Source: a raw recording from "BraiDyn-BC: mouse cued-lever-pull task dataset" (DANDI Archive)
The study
25 water-restricted, head-fixed mice were trained over 15 sessions to pull a lever with the right forelimb within 1 s of a tone and hold it for water. The collection relates cortex-wide activity to movement and learning.

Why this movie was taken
One of many routine recordings, not chosen for content. Awake male VGluT1-Cre::Ai162 mouse, training day 13 (24 of 333 trials rewarded). Wide-field GCaMP6s in excitatory neurons through intact skull; population calcium, not single cells. Olfactory bulbs top, visual cortex bottom, left hemisphere left. Left panel: blue-excited fluorescence, fixed contrast. Right: blue minus violet dF/F (reduces blood-flow signals; some remain on vessels), against each pixel's 25th percentile, -8.6% black to +35.2% white. Clip 0 to 59.4 s, 199 frames, about 0.3 s each (9 raw frames averaged); spatial scale not recorded. Tones (0.2 s): too-short pulls at 0.3, 20.7 s; missed at 3.8, 8.0, 12.1, 16.2, 27.6, 32.0, 36.6, 43.2, 47.9, 52.9, 57.6 s. No water. Lever pulled 0.6, 21.3, 23.2, 24.1, 39.3 s; lick 38.6 s. Load-sensor body movement was above session average at 20-26, 30-32 and 36-42 s.

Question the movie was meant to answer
Does activity across dorsal cortex change with tones, pulls or body movement, and if so where and when?

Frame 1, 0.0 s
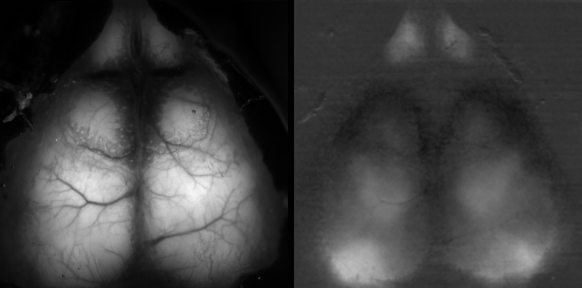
The dorsal cortex of an awake mouse is seen here through intact skull: paired olfactory bulbs in front, then frontal motor areas, limb and trunk somatosensory cortex, and visual cortex behind. GCaMP6s sits in VGluT1-Cre excitatory neurons, so each pixel pools calcium from many cell bodies, dendrites and axons. The indicator decays over roughly a second, blurring brief spiking. In other mice, thalamic input, long-range and callosal connections and arousal make these areas rise and fall together, often symmetrically, and movement commonly recruits much of the dorsal cortex. The experiment asks whether tones, forelimb pulls or body movement drive such changes here; auditory cortex lies far lateral, so a tone may show poorly.

Just before the first tone, activity is already uneven and broadly bilateral. Posterior cortex, probably visual areas, is well above its low reference level on both sides, most strongly on the left; a weaker pair of patches lies in what is probably limb somatosensory and adjoining parietal cortex. The olfactory bulbs are also raised, perhaps with sniffing. Frontal motor cortex stays low, with its anterior margins lowest. This pattern precedes the tone and pull, so it reflects ongoing activity, possibly left over from earlier behaviour, though residual blood-flow signal could contribute.

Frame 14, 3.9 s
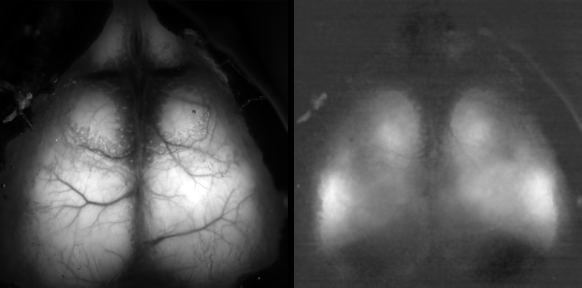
The cortex switches from a posterior-dominated state to a frontal and lateral one. As the tone sounds at 0.3 s, anterolateral frontal cortex flashes on both sides, rising by about 10% while parietal and visual calcium dips, and it has faded again at 0.6 s, the time of the pull. That could be a tone response or preparation, but similar flashes at 1.5 and 2.4 s follow no new tone or pull, so spontaneous frontal flickering at roughly 1 s intervals is as likely. The pull itself brings no forelimb-specific or one-sided rise. Parietal and somatosensory calcium sinks, apart from a brief recovery at 0.9 s, and by 2.1 s nearly all of dorsal cortex is low, visual cortex and the bulbs last. From 2.4 s paired medial frontal and lateral patches ignite, strengthening to 3.9 s as activity fills the intervening somatosensory and parietal cortex.

The lateral patches are probably whisker barrel cortex and the frontal ones motor cortex. Since these areas are reciprocally connected and whisking recruits both in other mice, a whisking bout or arousal change is a reasonable guess, with no whisker record here to test it. This rise precedes the 3.8 s tone, so that tone did not start it. Visual cortex dips below reference meanwhile, though residual blood-flow signal could contribute.

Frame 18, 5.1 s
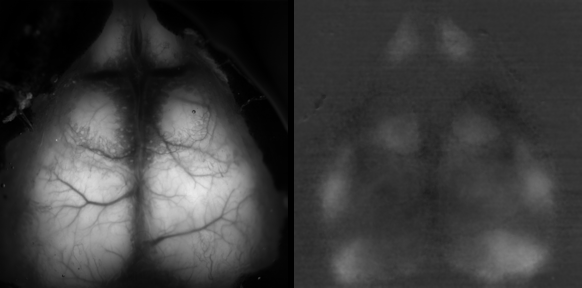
Activity sweeps from the frontal and lateral network back into visual cortex, then subsides, so the cortex again shows the opposition between front and back seen at the start. By 4.2 s the lateral, probably barrel, and anterior frontal areas fall, while visual cortex swings from below reference to raised on both sides and the olfactory bulbs rise with it. By 4.5 s visual cortex forms distinct patches and the anterior frontal margins dip below reference. At 4.8 s the lateral patches briefly strengthen again as medial posterior cortex, probably retrosplenial, drops. By 5.1 s somatosensory and parietal cortex are quiet, leaving weak paired activity in the bulbs, medial frontal, lateral and visual areas.

The visual rise follows the missed 3.8 s tone by under half a second, but a similar pattern preceded the first tone, so spontaneous or arousal-linked switching is equally plausible. With no pull and no above-average movement, such patterns evidently do not require either. Some of the fast fall may be residual blood-flow signal.

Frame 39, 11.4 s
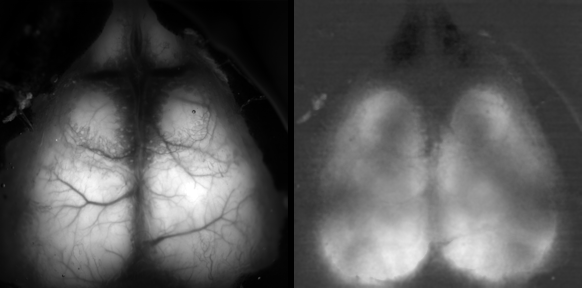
Excitatory activity returns briefly to posterior cortex, moves to anterolateral frontal cortex, then builds into a nearly cortex-wide rise. Visual cortex has faded by 6.0 s while the probable barrel patches persist, but by 6.6 s visual and somatosensory-parietal cortex and the bulbs rise together, much as in the first frame, with no tone, pull or above-average movement to prompt it. By 7.2 s medial frontal and probable retrosplenial cortex fall below reference as anterolateral frontal cortex takes over. This frontal activity, strong before the 8.0 s tone, then flickers, peaking about once a second up to 11.4 s, while visual cortex and the bulbs sink below reference.

The medial strip recovers by 10.5 s. Visual cortex then swings from low to among the most active areas by 11.4 s, with medial cortex and the frontal flicker also high and probable barrel cortex lagging. The bulbs stay low, so their earlier pairing with visual cortex is not fixed.

The surge begins more than 2 s after the missed 8.0 s tone and before the next, without a pull or above-average movement. It is therefore probably internally generated, perhaps an arousal shift acting through thalamic and neuromodulatory inputs. Raw posterior fluorescence also brightens, supporting a calcium rise, though residual blood-flow signal may deepen the midline dip.

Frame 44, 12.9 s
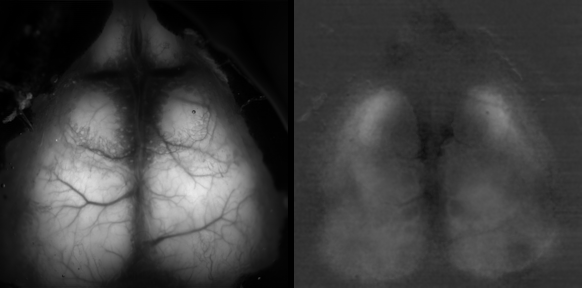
The surge concentrates in posterior and medial cortex, peaks, then collapses as excitatory activity shifts forward. From 11.4 to 12.0 s calcium builds through parietal cortex and along the midline into medial frontal cortex. It is strongest at about 12.0 s in medial posterior cortex, probably retrosplenial and adjoining visual areas, although a weaker patch inside visual cortex on each side fills in only by about 12.3 s. Anterolateral frontal cortex meanwhile falls toward reference. By 12.6 s the posterior signal has roughly halved and frontal activity returns; by 12.9 s paired anterolateral frontal crescents dominate, the midline is near or below reference and the bulbs recover toward it.

The posterior rise is well advanced by 11.7 s, so the 12.1 s tone did not start it. The tone could have hastened the switch, but a similar frontal flash came at 11.4 s without one, so ongoing alternation between networks is as likely. With no pull, the frontal rise cannot be called a forelimb command. The posterior signal halves within about 0.5 s, at or beyond the usual half-decay of GCaMP6s (0.4 to 0.7 s in other mice [PMC4177405]), suggesting abrupt silencing, perhaps exaggerated by blood-flow signal.

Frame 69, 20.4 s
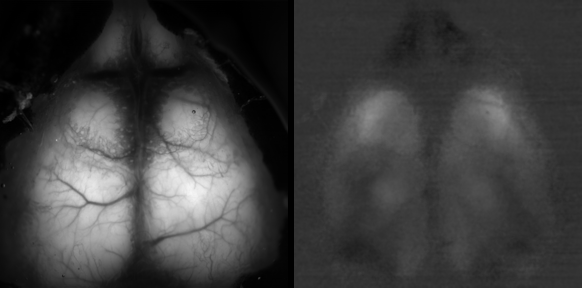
Excitatory activity stays forward, spreads into a somatomotor network, passes to visual cortex and returns to anterolateral frontal cortex. At 13.5 s the frontal crescents persist over a trough in midline and visual cortex; by 14.1 s moderate activity fills most of both hemispheres, with the bulbs below reference. From 14.4 to 15.3 s it condenses into strong paired lateral patches, probably barrel cortex, with weaker medial frontal and parietal partners, before the 16.2 s tone.

Visual, retrosplenial and parietal cortex begin rising together at 15.9 s, also before that tone. By 16.8 s visual cortex is strongest, the bulbs are slightly raised and the anterior frontal margins are below reference, as after the 3.8 s tone. The tone may have added to this rise but did not start it, and the visual collapse around the 12.1 s tone argues against a fixed response. Frontal crescents return from 17.4 s and wax and wane, strong at 19.2 and 20.1 s, with probable barrel patches between them as visual cortex falls below reference. A brief limb-area patch, stronger on the left, appears at 18.6 s without a pull. Residual blood-flow signal may deepen the visual trough.

At 20.4 s the frontal areas are still raised. Movement averages above normal from 20 s, but its onset within that 2 s sample is unknown; the frontal activity began well before it.

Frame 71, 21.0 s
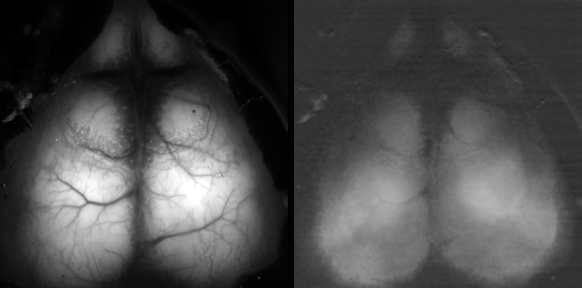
Excitatory activity leaves anterolateral frontal cortex and ignites across sensory cortex on both sides. By 20.7 s the frontal crescents have faded to weaker medial frontal activity, while a band runs from what is probably limb and trunk somatosensory cortex out to barrel cortex. Visual cortex lags, staying low at 20.7 s and filling in by 21.0 s as the somatosensory and parietal focus strengthens; the bulbs swing from below to above reference.

This is the first large surge here during above-average body movement, so touch and proprioceptive feedback plus arousal are a likely drive, although movement is known only as a 2 s average and its onset cannot be ordered against the calcium rise. The 20.7 s tone falls too close to the onset to be separated from it, but earlier tones drew no such pattern. The surge precedes the 21.3 s pull, so preparation could contribute, yet it is slightly stronger on the right, opposite to a simple right-forelimb command. Raw fluorescence brightens too, supporting calcium.

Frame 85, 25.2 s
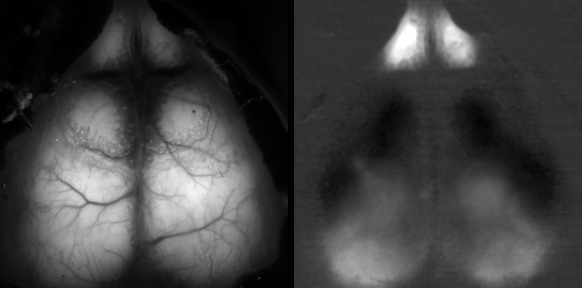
Excitatory activity settles into a sustained somatosensory-parietal and visual state, then collapses before the movement bout ends. As the lever is pulled at 21.3 s, calcium jumps mainly in the left hemisphere, along a band from probable forelimb somatosensory cortex back through lateral and posterolateral cortex, while frontal cortex falls. This reverses the right bias at 21.0 s and is the side expected for right-forelimb input, though the band is wider than forelimb cortex. At 23.1 s, close to the next pull, lateral somatosensory cortex rises again on both sides, more widely on the left, with a smaller frontal rise. The state lasts to about 24.0 s, longer than one brief GCaMP6s transient, so ongoing bodily feedback and arousal probably renew it.

No such increment accompanies the 24.1 s pull: the somatosensory focus is already fading and has halved by 24.6 s, and by 25.2 s frontal and lateral somatosensory cortex are below reference while visual cortex stays moderately raised. Neither pulling nor movement therefore guarantees high activity here. The bulbs rise early, to about 19% at 21.9 s, dip at 23.1 s, then climb to about 35% on the left and 27% on the right at 25.2 s, perhaps with sniffing. Blood-flow signal may deepen the frontal and lateral troughs.

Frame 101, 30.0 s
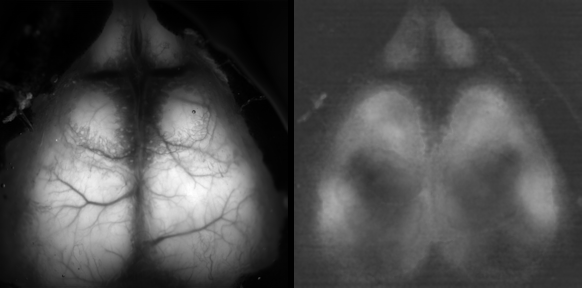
Excitatory activity goes quiet across most of dorsal cortex as the movement bout ends, then rebuilds from the front. By 26.1 s the remaining parietal and visual activity has collapsed, leaving the bulbs raised, and at 26.4 s nearly all of cortex is below reference. By 26.7 s anterolateral frontal crescents are active while somatosensory to visual cortex stays low. Lost bodily feedback or falling arousal could contribute, but the decline began during movement. Delayed blood-flow signal may deepen the trough, yet posterior cortex briefly recovers at 27.3 s, most in limb somatosensory cortex, and drops again by 28.8 s, quicker than a slow vascular change alone would predict.

That recovery comes before the missed 27.6 s tone and is already fading when it sounds, so the tone neither caused it nor drew a visible rise of its own. Frontal activity spreads medially by 29.1 s, and by 30.0 s strong paired barrel patches join it, with the midline moderately raised but limb and parietal cortex still low. This resembles the frontal-barrel state at 3.9 s, supporting a recurring network. Frontal spread precedes the next movement bout, so preparation, whisking or spontaneous switching remain possible.

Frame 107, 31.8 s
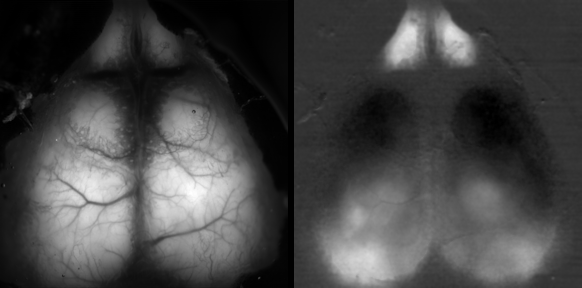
Excitatory activity moves from the frontal-barrel network into posterior cortex as the second movement bout begins. Limb and parietal cortex, quiet at 30.0 s, fill in by 30.3 s, when essentially all of dorsal cortex is raised together. Frontal and barrel signals then fall while paired somatosensory-parietal foci strengthen to about 31.2 s, compact on the right and broader on the left. By 31.8 s these foci are weakening, visual cortex dominates, especially on the left, and frontal cortex is far below reference on both sides.

The sequence resembles the first bout but runs faster and without a pull, so it does not require lever pulling; bodily feedback plus arousal is a likely drive. The foci rise and begin to fade before the 32.0 s tone, which therefore had no part in them. The bulbs climb steadily to roughly 25%, close to but below their peak near the end of the first bout, perhaps through sniffing. Raw frontal fluorescence dims as well, so the frontal fall is not produced by the blood-flow correction alone, though movement-linked blood flow may alter its depth.

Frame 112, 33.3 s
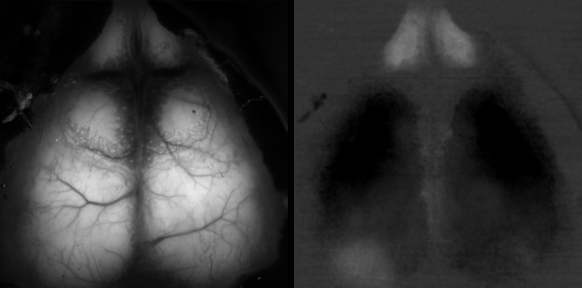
Excitatory activity collapses across dorsal cortex as the second movement bout ends. Visual cortex first strengthens slightly to 32.1 s, still clearly stronger on the left, then eases by 32.4 s. The steepest fall comes by 32.7 s, when parietal and visual calcium drops together on both sides. By 33.3 s only a weak left visual patch stays raised, while the trough spreads from frontal cortex back through lateral somatosensory cortex.

A similar quieting ended the first bout, so loss of bodily feedback and falling arousal are a reasonable explanation, perhaps with shared inhibition or withdrawn thalamic drive. The missed 32.0 s tone coincides with the bout's end, so its contribution cannot be separated. Raw posterior fluorescence dims too, supporting a real calcium fall, but delayed blood flow may deepen the trough; the faint midline strip probably reflects the venous sinus rather than spared neurons. The bulbs decline more slowly and stay raised, perhaps as sniffing subsides.

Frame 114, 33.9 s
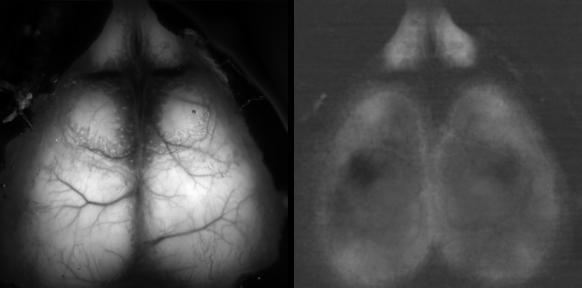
Excitatory activity rebounds across dorsal cortex within 0.6 s, replacing the post-movement trough with a modest, bilateral rise. By 33.6 s frontal cortex has largely returned to reference, and medial posterior cortex, probably retrosplenial, rises beside the midline. Limb and lateral somatosensory cortex lag as shrinking paired low spots. By 33.9 s anterolateral frontal, lateral and visual cortex form the most active rim around a moderately raised centre, with a small low focus remaining in probable limb or face somatosensory cortex, deeper on the left.

No tone, pull or above-average body movement accompanies this, so it is probably internally generated, perhaps a release from shared inhibition or renewed thalamic and arousal drive. Frontal recovery also followed the first bout, but there posterior cortex stayed suppressed; here both recover nearly together. So rapid a reversal argues against a slow vascular change as the trough's sole cause, although outlined vessels show residual blood-flow signal. The bulbs stay raised throughout, partly independent of the cortex.

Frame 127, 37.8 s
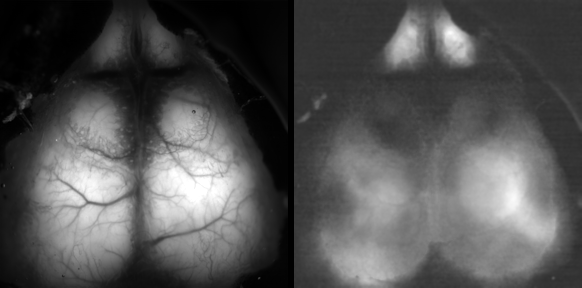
Excitatory activity collapses once more, rebuilds from the front, then surges through sensory cortex as the third movement bout begins. The 33.9 s rebound was only transient: by 34.5 s nearly all dorsal cortex is below reference except a weak left visual patch. By 35.1 s frontal cortex and faint lateral, probably barrel, patches recover, and by 35.4 s this grows into a broad rise across frontal, lateral and probable retrosplenial cortex, with visual cortex weak and a small low spot left in probable limb or face somatosensory cortex. It fades within 0.6 s, before the next tone.

A moderate bilateral rise at 36.6 s, strongest in visual cortex, gives way by 37.2 s to strong somatosensory-parietal foci as frontal cortex fades. The right focus is larger and intensifies along its posterolateral edge to 37.8 s, perhaps reflecting more left-sided bodily input. No pull has occurred, and the second bout produced similar foci without a tone at onset, so bodily feedback plus arousal is the likelier drive, although the 36.6 s tone could contribute. The bulbs dip, then climb steeply with this bout, perhaps through sniffing. Raw posterior fluorescence brightens too, supporting calcium.

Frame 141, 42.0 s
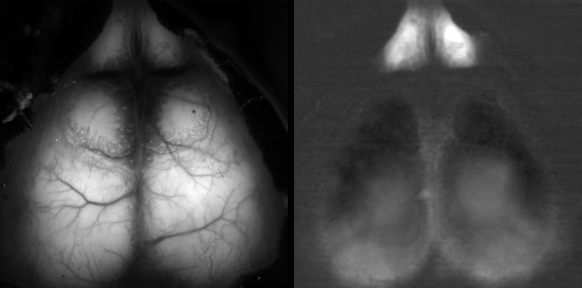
Excitatory activity peaks across sensory cortex, contracts into paired somatosensory-parietal foci, then fades before the third movement bout ends. At 38.4 s most of dorsal cortex is raised, strongest along the right posterolateral edge. By 38.7 to 39.0 s the left focus has strengthened to match the right, probably in hindlimb and trunk somatosensory cortex, while paired frontal areas drop toward and then slightly below reference. The trough then spreads into lateral somatosensory cortex, and by 42.0 s only weak foci and visual activity, slightly stronger on the left, remain.

The surge predates the 38.6 s lick and 39.3 s pull, though its sharpest peak follows the lick within about 0.5 s. The pull brings no left forelimb-specific rise, and by then posterolateral activity is already falling, so bodily feedback and arousal remain the likelier drive. Adaptation or inhibition could explain the fading during movement. Raw frontal fluorescence barely dims in this bout, unlike the second, so the frontal dip depends largely on the blood-flow correction and is weak evidence of silencing. The bright midline vessel signal probably reflects blood volume. The bulbs reach at least 35%, the display limit, between about 39 and 41 s, perhaps with vigorous sniffing, and outlast the cortical surge.

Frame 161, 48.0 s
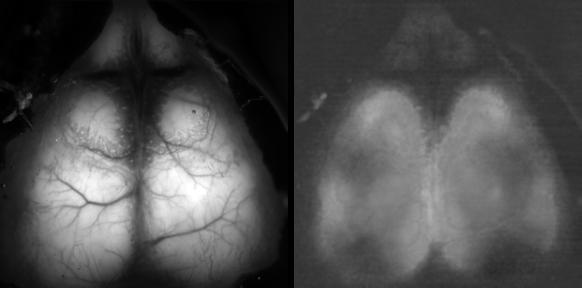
Excitatory activity returns to the front as the third movement bout ends, then alternates between frontal-dominated and broader states. By 42.9 s paired anterolateral frontal crescents replace the somatosensory-parietal foci, as after the first bout, while lateral somatosensory cortex falls below reference. That trough lifts abruptly at 43.5 s, when limb and lateral somatosensory cortex rise on both sides beneath the crescents, eases off from 44.1 s, and deepens again by 45.0 s as the crescents fade. From 45.3 s a broad bilateral rise joins frontal, medial and then lateral, probably barrel, cortex. The crescents dominate again around 47.1 s, and broad activity returns from 47.7 to 48.0 s, with probable retrosplenial cortex raised but lateral visual cortex low.

The frontal rise precedes the missed 43.2 s tone, but the somatosensory rise at 43.5 s comes within about 0.3 s of it and could be a response. A similar rise came at 27.3 s before any tone, however, and the last broad rise begins before the 47.9 s tone, so recurrent network or arousal fluctuations are as likely, with no pull or above-average movement. The bulbs decline to near reference, perhaps as sniffing subsides. The persistent midline strip probably includes residual sinus blood-flow signal.

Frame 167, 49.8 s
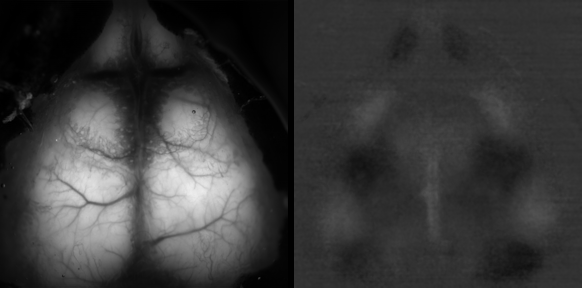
Excitatory activity cycles through frontal, posterior and lateral networks in under 2 s, then collapses. The broad rise peaks at about 48.3 s, with lateral, probably barrel, cortex strong and visual cortex filling in. By 48.6 s it contracts to anterolateral frontal crescents, and by 48.9 s visual and probable retrosplenial cortex surge together on both sides while limb and lateral somatosensory cortex fall. The posterior surge fades as quickly, leaving frontal and lateral patches by 49.5 s. At 49.8 s only weak remnants of these persist, with somatosensory and visual cortex and the bulbs below reference.

The visual surge comes about 1 s after the missed 47.9 s tone, later than after the 3.8 and 16.2 s tones, so a fixed tone response is unlikely. With no pull or above-average movement, rapid switching through corticothalamic and callosal loops is a reasonable guess. The final trough may be deepened by residual blood-flow signal, which probably also explains the midline strip outlasting the cortical fall.

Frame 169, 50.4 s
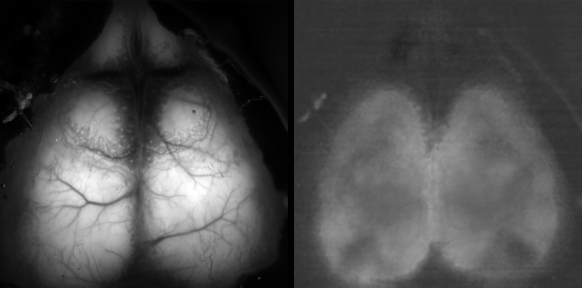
Excitatory activity rebounds from the trough into a nearly cortex-wide, bilateral rise within 0.6 s, recruited in steps. By 50.1 s medial frontal cortex and a pair of posterolateral patches lead, with weaker anterolateral frontal and probable retrosplenial activity, while foci in probable limb or face somatosensory cortex and in visual cortex stay low. The posterolateral patches lie behind the earlier barrel patches, so they may be the rear of barrel cortex or neighbouring visual or auditory areas. By 50.4 s those somatosensory foci have largely filled in, and frontal, lateral and posterior cortex form a raised rim around a slightly weaker parietal centre. A small patch within visual cortex lags on each side, as in the surge near 12 s.

No tone, pull or above-average movement accompanies this, and the last tone was over 2 s earlier, so it is probably internally generated. As at 33.9 s, shared thalamic or arousal drive after a quiet period could recruit both hemispheres, with callosal coupling keeping them matched. The bulbs remain near or below reference, which argues against a uniform illumination change and suggests the drive is largely cortical.

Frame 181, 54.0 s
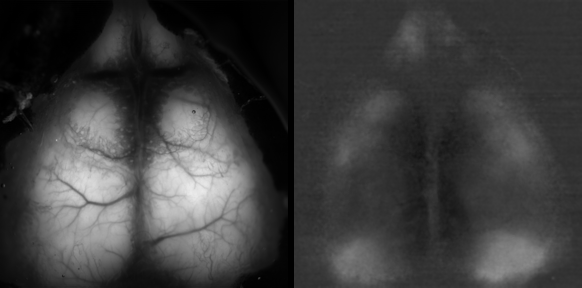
Excitatory activity travels from the frontal rim into posterior cortex, peaks, then collapses to a midline-suppressed state. At 51.0 s anterolateral frontal cortex is raised while visual patches drop further, most on the right. By 51.3 s medial posterior cortex, probably retrosplenial and medial visual, surges, and by 51.6 s activity runs along the midline into medial frontal cortex, much as near 12 s. By 52.2 s the strongest calcium is posterolateral, especially on the right, while anterolateral frontal and lateral somatosensory cortex have fallen. Without a pull or above-average movement, this sequence is probably internally generated, perhaps a low-arousal wave spreading through corticocortical and thalamic loops.

The surge has already dropped sharply at 52.5 s, before the 52.9 s tone, then partly recovers in visual and retrosplenial cortex at 52.8 s. That second, smaller rise falls in the same frame as the tone, too close to credit it, and decays over the next second as the tone goes without a pull. The bulbs then rise slightly, perhaps with arousal or sniffing. By 54.0 s paired visual and weaker anterolateral patches flank a midline trough, resembling 7.2 s, which followed no recent tone. Residual blood-flow signal may exaggerate the trough.

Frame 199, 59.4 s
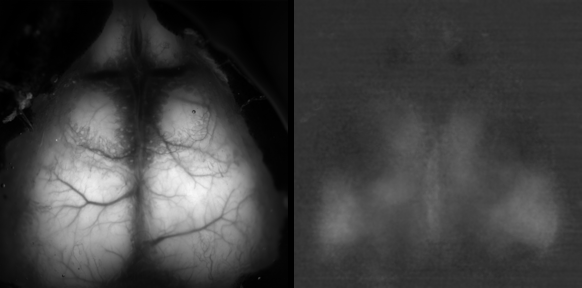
Excitatory activity keeps switching between bilateral networks without above-average body movement or a pull. By 54.9 s the visual patches have collapsed and anterolateral frontal and lateral cortex form a raised rim. Activity then moves to medial frontal, parietal and right posterolateral cortex by 55.8 s. At 56.7 s visual cortex is moderately raised only on the right, an asymmetry lasting under a second, so coupling between hemispheres does not enforce symmetry.

Calcium rises nearly cortex-wide from 57.3 s, with visual patches lagging as at 50.4 s, and continues at 57.6 s. The rise therefore begins before the 57.6 s tone. By 58.5 s cortex falls below reference while the left bulb in particular stays raised. The tone could contribute, but similar collapses occurred without one; blood flow may exaggerate this one. Frontal crescents reappear at 58.8 s, and at 59.1 s paired posterolateral and medial frontal activity returns, weakening by 59.4 s.

Across the clip, movement bouts most consistently accompany somatosensory-parietal surges; tones and pulls show no fixed response. Ongoing arousal and recurrent network dynamics probably drive much of the rest.

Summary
Excitatory neurons across dorsal cortex work here as a few mostly bilateral networks, probably coupled by callosal, corticocortical and thalamic loops and shifted by arousal. GCaMP6s reports their pooled calcium.

Visual cortex and the bulbs are raised at 0.0 s. Activity then alternates among frontal, lateral (probably barrel), medial and visual areas, with frontal-barrel activity at 3.9 s, a posterior surge peaking at 12.0 s and frontal crescents that flicker roughly once a second, strong at 13.5 and 20.1 s.

Three movement bouts each accompany somatosensory-parietal and visual surges (about 21 to 24, 31 to 32 and 37 to 40 s), while frontal signal falls. The surges fade before or around the end of each bout, and frontal activity returns afterward, at 26.7, 33.9 and 42.9 s. Without a pull or above-average movement, activity still reorganises within a second or less: broad at 48.0 s, collapsed at 49.8 s, rebounding by 50.4 s, posterior again at 51.3 to 52.2 s, and posterolateral and medial frontal at 59.1 s.

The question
The movie answers partly. Activity clearly changes with body movement: somatosensory-parietal and visual cortex rise early in all three bouts (from 20.7, 30.3 and 36.6 s). Three bouts, with movement averaged over 2 s, show association, not cause or order, and similarly large changes occur without movement (12.0, 50.4 s).

Pulls show no consistent response. The 21.3 s pull coincides with a mainly left-hemisphere rise, the side expected for the right forelimb, and a left-biased rise comes near the 23.2 s pull, but those at 0.6, 24.1 and 39.3 s bring none, and all but the first fall inside movement bouts. Tones show no fixed response: the limb and parietal change around them ranges from a fall to a rise, and many changes, including the visual rise before 16.2 s and the rebound at 27.3 s, start first. In a day-11 recording of this mouse, limb somatosensory cortex rose around each of nine tones, which came with licking. Here it mostly ignores the tones, so disengagement may explain the difference. Averaging many trials, with movement modelled separately, could reveal weaker effects.

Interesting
1. Frontal signal falls during movement (31.8, 39.3 s), although this region includes motor areas. Active suppression, or a switch away from a resting frontal state, could explain this. The fall is clear in raw fluorescence in the second bout but nearly absent there in the third, so silencing is only moderately certain. It recurs in a rest recording of this mouse but not in its day-11 task recording. Inspecting the violet channel and recording frontal spikes during bouts would test it.

2. The bulbs climb in all three bouts and outlast the cortical surge (24.6 to 26.1, 31.8 to 33.3, 39.3 to 42.0 s); in the first they rise by 21.9 s, dip, then peak at 25.2 s. They also rise with movement in three other recordings. Sniffing could drive mitral and tufted cells separately from cortex. The timing is fairly secure, the cause a guess. Nasal airflow recording, or blocking a nostril, would test it.

3. A small patch within visual cortex lags on both sides during broad rises (about 12, 50.4 and 57.3 s). It could be a visual area with different thalamic input or state dependence. Its recurrence is fairly secure, its identity uncertain. Retinotopic mapping and pupil recording would test this.

